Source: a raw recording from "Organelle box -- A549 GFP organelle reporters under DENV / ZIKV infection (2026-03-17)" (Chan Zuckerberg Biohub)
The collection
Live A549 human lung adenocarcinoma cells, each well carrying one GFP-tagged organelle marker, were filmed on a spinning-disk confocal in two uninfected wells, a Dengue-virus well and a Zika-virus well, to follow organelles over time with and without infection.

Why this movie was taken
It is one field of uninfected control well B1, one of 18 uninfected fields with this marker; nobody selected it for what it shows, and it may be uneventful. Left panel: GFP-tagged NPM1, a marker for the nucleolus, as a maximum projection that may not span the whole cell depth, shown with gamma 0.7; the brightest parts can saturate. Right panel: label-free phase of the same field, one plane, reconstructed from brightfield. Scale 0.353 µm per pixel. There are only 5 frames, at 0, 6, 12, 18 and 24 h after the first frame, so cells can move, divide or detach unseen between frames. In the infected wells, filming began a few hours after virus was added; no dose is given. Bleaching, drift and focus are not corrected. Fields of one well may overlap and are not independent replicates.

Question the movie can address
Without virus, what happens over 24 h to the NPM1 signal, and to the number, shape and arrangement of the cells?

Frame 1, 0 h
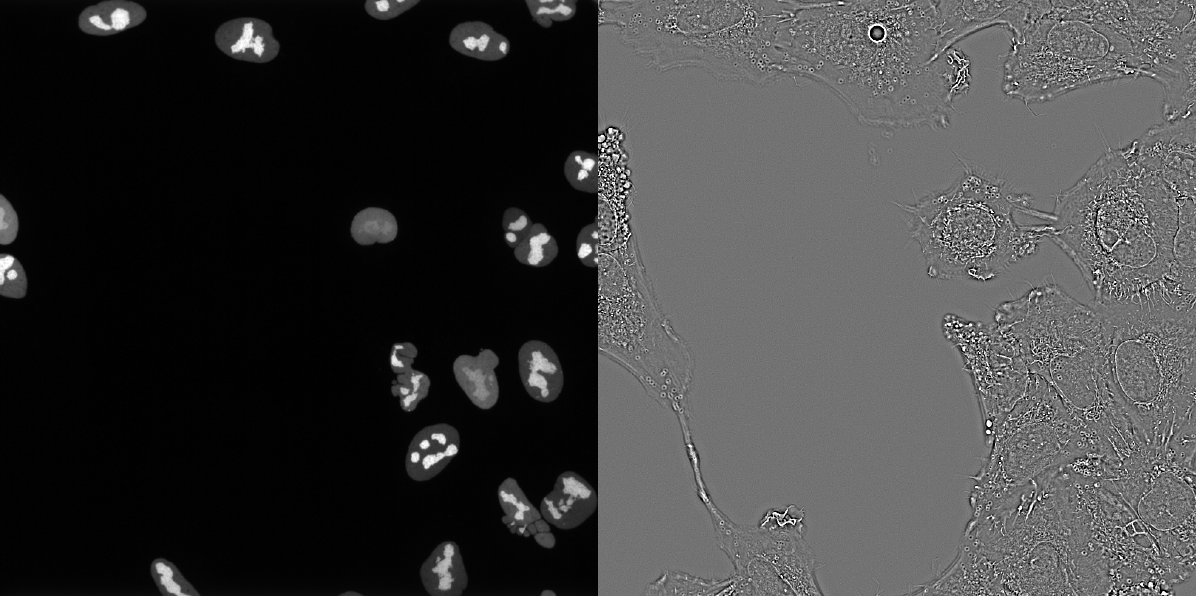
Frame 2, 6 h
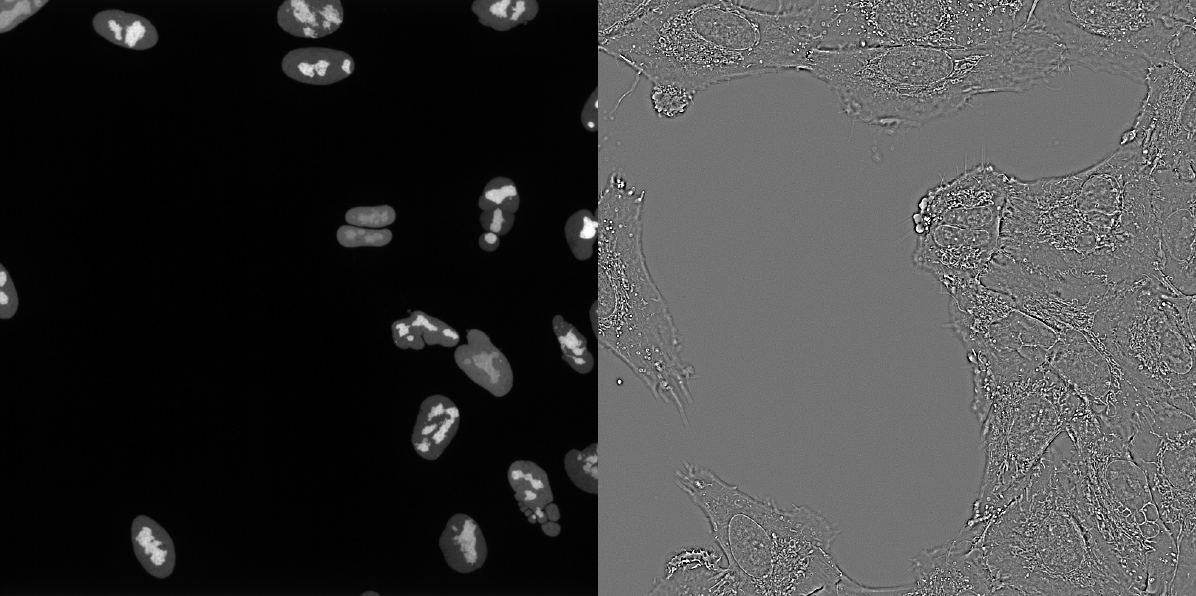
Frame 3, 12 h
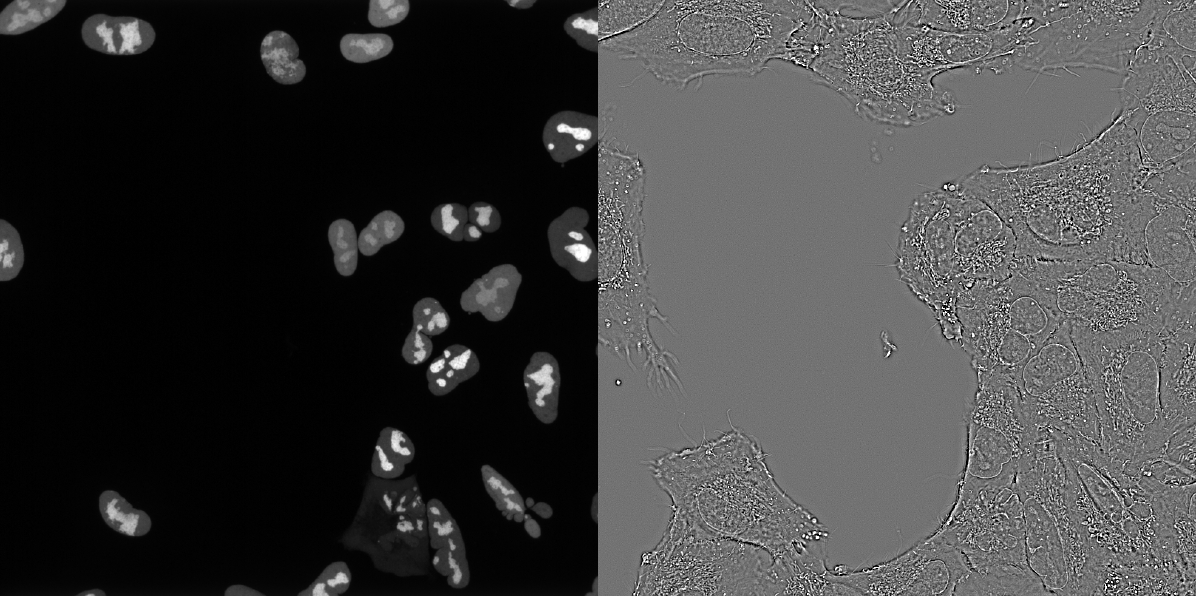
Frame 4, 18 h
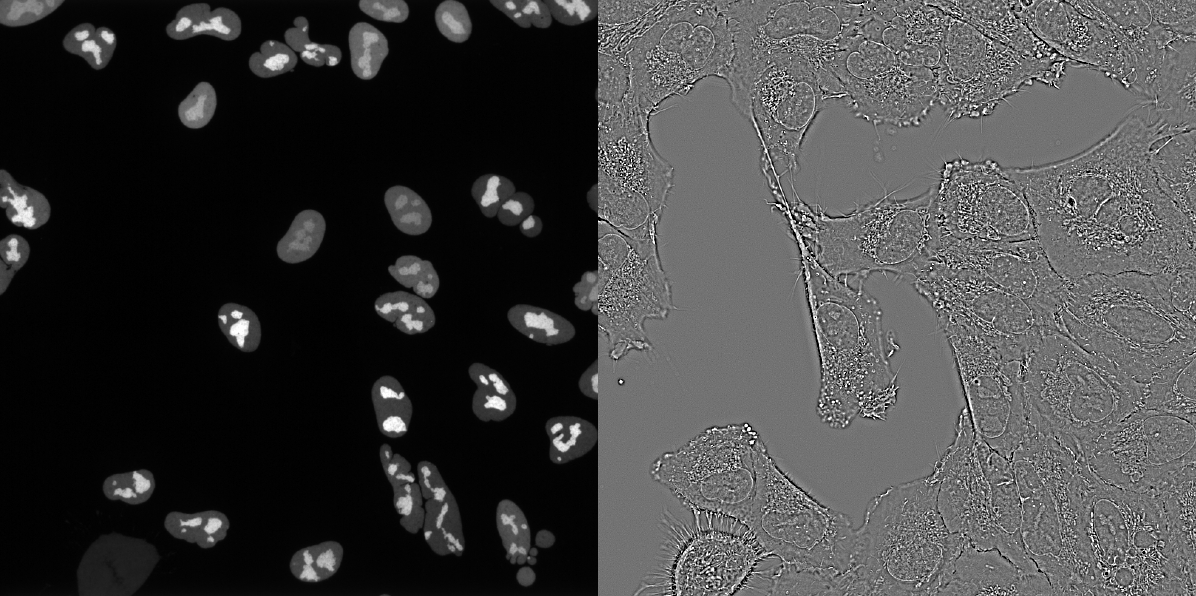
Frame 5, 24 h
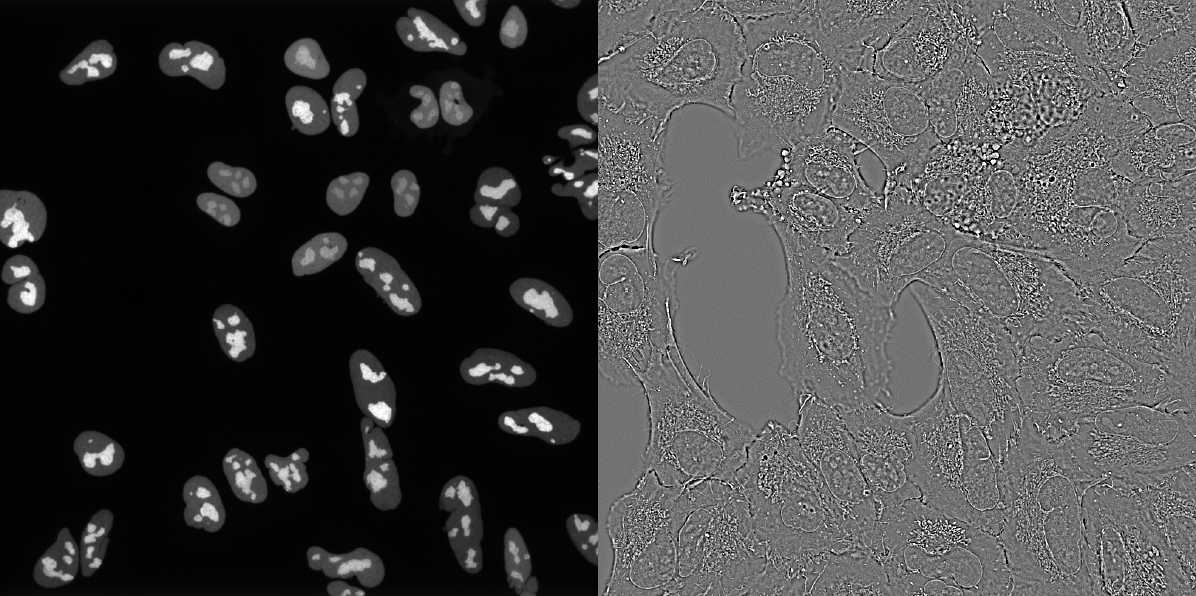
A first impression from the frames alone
A leaky spread cell keeps its nucleolar pieces, then a compartmentalised lobed nucleus occupies the site. Seen: dim NPM1 fills a spread cell around many small bright bodies and faint lobe outlines at 12 h. At 18 h the leak is absent and a lobed nucleus with nucleoli lies there, and a similar one remains at 24 h. Known: interphase envelope ruptures can be repaired, and misshapen nuclei are prone to them. Inference: this is probably rupture and repair with survival for about 12 h. If so, the mobile NPM1 pool escaped while condensed NPM1 stayed put, so nucleolar retention would tolerate a large drop in the surrounding concentration. Abnormal mitotic exit that produced a multilobed nucleus is the main alternative.

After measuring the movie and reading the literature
Leaky nucleus with nucleoli, probably later resealed
In one uninfected lung-cancer cell the nuclear protein NPM1 filled the whole cell at one time point while bright nucleoli remained in a crumpled nucleus, and six hours later a sealed nucleus of similar lobed shape lay in the same place, which suggests, but does not prove, that the nucleus broke and resealed.

What cannot be tested comes first: there is no envelope, NLS or DNA marker and no frame between 6, 12 and 18 h. Rupture, resealing and survival are inferences from 1 cell.

What is seen is clear. NPM1 normally sits in nucleoli with a weaker nucleoplasmic pool, and interphase cytoplasm is nearly black. At 12 h one flat cell is filled with dim NPM1 to its borders, while bright bodies lie inside a crumpled, multilobed nucleus. Cytoplasm was 0.027, nucleoplasm 0.060, nucleoli about 0.5, unsaturated. Maximum projection can distort these ratios and sums, but it cannot fill one cell beside dark neighbours.

The ordinary explanation is mitotic exit. The nucleus/cytoplasm ratio alone does not exclude it: 2.2 here, 2.2-9.6 in mitotic-exit cells. Nucleolar texture does better. None of 9 hazy mitotic-exit nuclei had contrast above 3.5, against 5.9 here, and 3 of 3 measured nuclei with compact nucleoli in recently divided or lobed cells had cytoplasm of 0.005 or less. The leaky cell is also flat and unblebbed. Loss of the nuclear barrier in an interphase-like cell is the best account, about 70%.

At 18 h the haze is gone and a sealed, slit nucleus with nucleoplasm of 0.117 lies there; a similar one remains at 24 h. No debris is seen. Identity rests on place and shape (about 80%), so the full sequence of rupture, repair and survival is about 55%. Published ruptures recover with a mean half-time under an hour (PMC4962089), compatible with the gap, and A549 nuclei rupture when contractility is raised (PMC5527285).

Evidence against: the only other cell with leaked NPM1 around bright bodies, in a Zika field, blebbed and became granular, so death is a live rival. Two nuclei at 12 h cannot be traced to 6 h, so a faulty division also remains possible, although the lobed neighbour is probably an undivided 6 h cell.

The stronger inference, that condensed NPM1 stayed put, is untested because no pre-leak frame exists. Compared with the 18 h nucleus, nucleoplasm was 51% and nucleolar sum 44%. An intact neighbour held its nucleoplasm steady (0.091-0.099), so the first difference is real; its nucleolar sum varied from 159 to 272, so the second is only suggestive. Body number, nucleolar brightness and whole-cell sum are uninformative. A two-fold drop is not a severe test of nucleolar retention.

No repeat of the sequence was found in 5 other movies. Reversible interphase rupture is well described; NPM1 through it was not found in the five papers opened. This is one example of a known kind, worth dense filming with an NLS reporter.

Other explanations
1. Defective sealing after an unseen division, giving a multilobed nucleus: about 22%. For: two 12 h nuclei cannot be assigned from 6 h; ratio 2.2 is also seen in a dividing pair; adjacent lobed neighbour. Against: compact nucleoli, flat shape, only one of the pair leaky. The neighbour matches the 6 h nucleus at (463,543) in position, dimness (0.088 to 0.091) and area (2142 to 2415 px), so it is probably that cell undivided, although its shape changed from round to lobed. Merges with rupture if the break came early in G1.
2. Dying cell, replaced by an incoming neighbour by 18 h: about 14%. For: the Zika-field cell with similar signal went on to look dead; nuclei move tens of pixels in 6 h. Against: flat, unblebbed, GFP retained, no debris, similar lobing at the site.
3. Normal telophase/early G1: about 4%. Against: nucleolar contrast (0 of 9 similar).
4. Nucleolar stress or altered NPM1 transport without rupture: about 4%. Against: isolated cell, neighbours normal. Not tested.
5. Optical artefact: about 1%. A maximum projection can stack cytoplasm over nucleus and distort ratios and sums, and may clip depth, but cannot fill one cell to its own borders beside dark neighbours; no saturation here.

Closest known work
Nearest opened: PMC4962089. Spontaneous interphase ruptures in LMNA-knockout fibroblasts; NLS reporter falls and recovers (mean half-time 54 min), severe ruptures with local nuclear contraction. Same: reversible loss of a mobile nuclear pool. Differs: mouse LMNA-null cells, NLS reporter, no nucleolar marker in the passages read. Left as possibly new: only how nucleolar NPM1 behaves during the leak, in one cell.
PMC5527285 (opened): envelope rupture and fragmentation in cancer cells including A549 after myosin phosphatase loss, shortly after mitosis or without it. Differs: induced; no nucleolar result in the passages read.
PMC9617480 (opened): laser rupture, NLS leakage, lamin C/BAF/cGAS; no nucleolar result in the passages read.
PMC11445188 (opened) and PMC13661264 (opened): rupture or leakage; no NPM1 or nucleolar passage found.
PMC8657813, PMC12715200, PMC11123513 (abstracts only): interphase rupture and ESCRT repair.
PMC4786410, PMC6265330 (abstracts only): NPM1 held in nucleoli by multivalent binding to R-motif proteins and rRNA, a reason it could outlast nucleoplasmic NPM1.
PMC3342953 (tried) was not in the open collection and was not checked.

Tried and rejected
Nucleus/cytoplasm ratio as a stand-alone test: rejected, since mitotic-exit cells overlap (2.2-9.6). Conservation of whole-cell NPM1 (363 vs 419) as support for redistribution: rejected, since the projected sum of an intact neighbour varied from 328 to 513 and a visible division changed it from 303 to 438. Nucleolar body count as evidence of fission and fusion: rejected. Lineage by nucleoplasmic brightness: informative for the dim neighbour only; leaky cell's predecessor not found. Automated search for cytoplasmic NPM1: also picked up a bottom-edge bright strip, and its ratio for the leaky cell (2.8-3.2) was inflated by nucleoli, so a check masks were used; the nuclear mask there is approximate and may miss lobes. No search found a paper following NPM1 through rupture, but searches cover titles and abstracts only.

